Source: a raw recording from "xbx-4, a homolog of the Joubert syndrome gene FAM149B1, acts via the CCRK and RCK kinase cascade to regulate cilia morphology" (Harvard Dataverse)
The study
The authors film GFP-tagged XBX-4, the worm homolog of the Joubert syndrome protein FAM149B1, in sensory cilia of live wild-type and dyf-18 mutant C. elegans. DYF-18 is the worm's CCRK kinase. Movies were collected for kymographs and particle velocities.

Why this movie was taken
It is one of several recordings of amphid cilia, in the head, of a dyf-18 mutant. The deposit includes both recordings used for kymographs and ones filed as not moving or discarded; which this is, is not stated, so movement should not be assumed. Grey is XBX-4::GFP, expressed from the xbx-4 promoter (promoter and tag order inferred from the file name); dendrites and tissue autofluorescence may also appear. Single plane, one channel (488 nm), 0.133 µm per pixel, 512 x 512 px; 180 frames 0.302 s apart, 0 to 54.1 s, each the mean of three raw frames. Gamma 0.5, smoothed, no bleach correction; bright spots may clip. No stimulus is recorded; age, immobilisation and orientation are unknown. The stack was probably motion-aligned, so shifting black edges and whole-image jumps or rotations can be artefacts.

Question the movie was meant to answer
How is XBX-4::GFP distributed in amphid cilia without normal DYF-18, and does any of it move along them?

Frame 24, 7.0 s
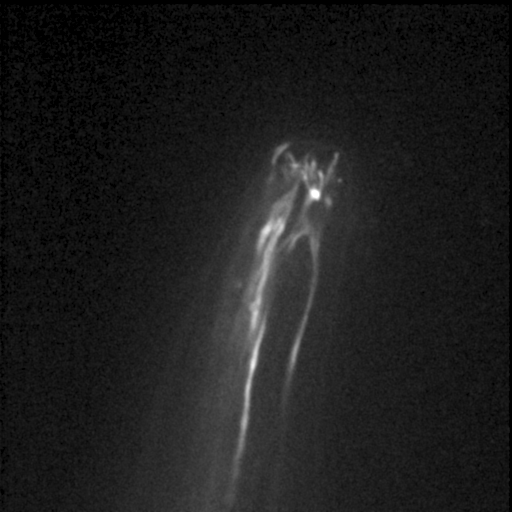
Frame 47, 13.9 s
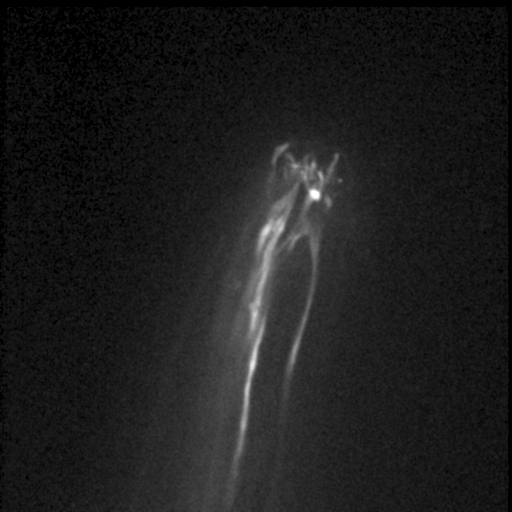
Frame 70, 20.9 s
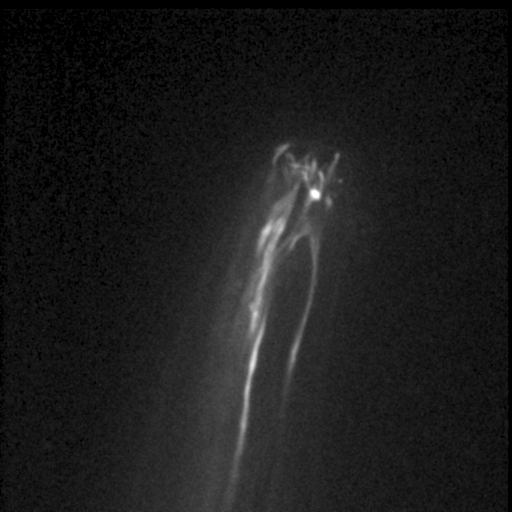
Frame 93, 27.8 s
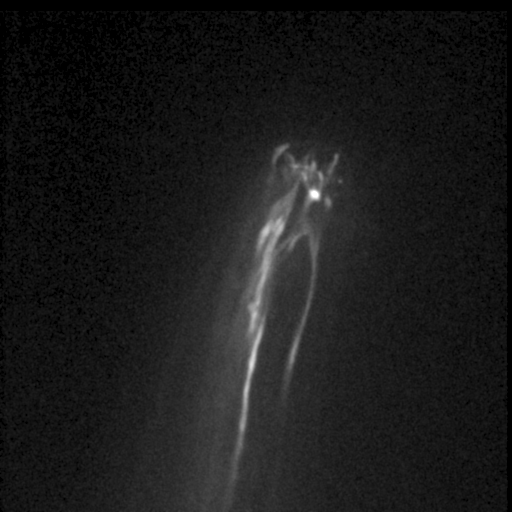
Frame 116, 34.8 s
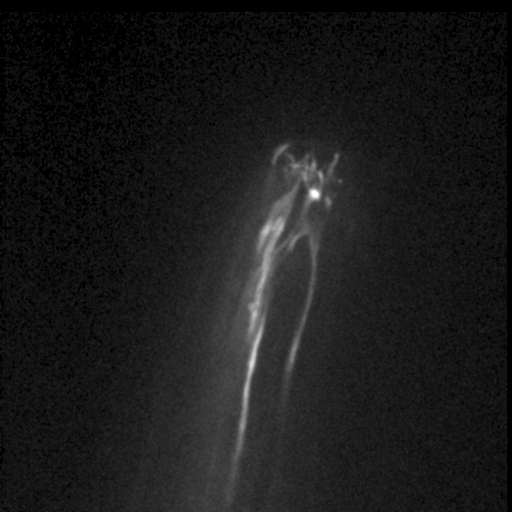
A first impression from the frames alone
One-way, slow forward flow of dim XBX-4 in a single cilium-like filament. The earlier notes measured faint brightness bands advancing toward the nose at about 0.6 µm/s, clearest from 21 to 35 s, with no backward flow resolved. The contact sheets are too coarse to show this directly. Slow anterograde IFT runs near this speed in other work (0.55 to 0.77 µm/s, cited in the notes), so XBX-4 probably rides kinesin-2 trains at least sometimes without normal DYF-18. If the missing return flow is real, XBX-4 could leave its train near the tip and diffuse back, or return transport could be weak in this mutant. Dim or fast return trains, or residual motion of a filament next to a very bright spot, are simpler explanations.

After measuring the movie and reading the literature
Slow outward flow of XBX-4 in one cilium
In one worm lacking normal DYF-18 kinase, faint patches of the ciliary protein XBX-4 travel toward the nose along one short cilium-like filament at about 0.6 micrometres per second, as ordinary ciliary transport would, and a dimmer return flow could have been missed.

Two tests the claim needs could not be run: imaging XBX-4 with a tagged transport protein, and comparing the same filament in wild type, which no opened movie shows. The strong movement is in 1 of 6 paths tested, in what is probably one animal, so nothing here shows an effect of losing DYF-18.

Cilia are supplied by intraflagellar transport: kinesins carry protein trains to the tip and dynein brings them back. XBX-4 acts in a kinase pathway (DYF-18, then DYF-5) that limits cilium length. The first reader saw faint XBX-4::GFP bands moving only toward the nose in one filament of a dyf-18 mutant.

The forward movement is real. Along a 2.7 µm curved filament beside a clipped bright spot, brightness bands advance at 0.55 to 0.65 µm/s through the first 40 s. No shuffled or block-rolled version out of 100 each, and none of 250 random lines, scores as high. Lines beside the filament are flat, and the signal survives realignment, wide sampling, max projection and removal of sideways motion. After the jump near frame 137 it remains, but slower. Averaging three raw frames, smoothing and the display curve could blur or hide dim, fast bands but would not create a preferred direction. The authors' alignment could leave motion; side lines argue against that here. Movie dyf-18_129, apparently the same animal, repeats it in frames 1-72. In its later frames side lines score nearly as high, so I do not count them.

One-way traffic is not established. No backward signal appears in frames 1-135. Added return bands as bright as the forward ones (about 4%) would have been detected in at least 92% of trials, but 2% bands were detected in only 52% at 0.6 µm/s and 8% at 1.2 µm/s. A return half as bright could therefore be missed. Weak hints of return exist at negative lags and in the late frames, and a neighbouring filament has a weak opposite bias.

The best explanation is ordinary anterograde transport. The speed lies between kinesin-II alone (0.55 µm/s) and both motors together (0.75 to 0.79 µm/s), and DYF-5 loss is reported to leave trains on kinesin-II. The motor, the carrier, the cell and the filament's polarity are inferred; it may not be an amphid cilium.

The deposit states that it holds velocities of moving XBX-4::GFP in dyf-18 amphid cilia, so movement is the authors' own subject; the paper could not be opened. The nearest paper read shows related kinases moving both ways at transport speed. What is left is one clean speed and an unresolved return.

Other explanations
1. Residual motion or pixel-step alignment beside a bright spot (about 5%). For: sub-pixel drift and a jump near frame 137; image motion does create such scores in late frames of dyf-18_129; lateral displacement itself has a weak forward trend (0.08). Against: in this movie side lines are flat and the peak survives alignment, wide bands, max projection, trimming and regression of lateral motion.
2. Leakage of focus brightness (about 2%). Against: focus fluctuation is 1%, its correlation fades from about 0.3 to 0 along F1, and trimming strengthens the signal.
3. Chance or choice of line (under 1%). Against: above all 250 random lines and every shuffle.
4. Reversed polarity, the flow being retrograde (about 5%). Against: slower than published worm retrograde speeds, 1.1-1.35 µm/s. Polarity was not tested.
Within transport, for the missing return:
5. XBX-4 leaves trains near the tip and diffuses back (about 15%). For: return bands as bright as the forward ones would probably be seen. Against: bands half as bright would not; diffusion was not tested.
6. Return transport weakened by loss of DYF-18 (about 10%). For: mammalian CCRK is linked to retrograde trafficking (abstract only). Against: no wild-type filament to compare, so untested.

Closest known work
Nearest paper opened: PMC4171540 (passages read). GFP-ICK and GFP-MOK, mammalian kinases of the DYF-5 family, move both ways at about 0.45 µm/s with IFT; it also states that dyf-5 loss makes the worm IFT complex travel with kinesin-II. Same pathway; different protein and cells; retrograde seen. What is left as new is a speed for XBX-4 in one nose filament, and the source has probably measured XBX-4 speeds already.
PMC3112216 (passages read): worm IFT-dynein components, anterograde 0.75-0.79 µm/s in middle segments, XBX-1 0.55 µm/s in osm-3, retrograde 1.1-1.35 µm/s. Same speed range, different protein and genotype.
PMC8692433 (source, not openable): per the record, XBX-4::GFP kymographs and velocities in the same genotypes.
PMC1855366 (Burghoorn 2007, not openable): source for the dyf-5 effect.
PMC9391949 (passages read): DYF-18 upstream of DYF-5, XBX-4 regulates DYF-18; no XBX-4 transport in the passages read.
PMC13126320 (passages read): xbx-4 behaviour; no transport in the passages read.
PMC8500422 (abstract only): CCRK and retrograde trafficking.
PMC5662288 (abstract only): kinesin-II leaves trains at the Chlamydomonas tip and diffuses, a precedent for the one-way reading.

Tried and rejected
Field-wide scan with a loose criterion: hits did not exceed frame shuffles in any movie except the jump-affected late frames of dyf-18_129 (83 against 45), so it is not evidence. In the first scan the F1 score was 0.140 against a shuffle maximum of 0.060; arrows elsewhere mostly peak at the lowest tested speeds and often point across filaments, read as edge motion. Late frames of dyf-18_129 were first counted as a repeat and are now dropped. Streaks in F3 and F4 seen by eye: F3 is null; F4 has a weak slow-backward bias. The first injection test put the forward signal near 5%; the matched test puts it near 4%. Shear averaging had no matched backward null.

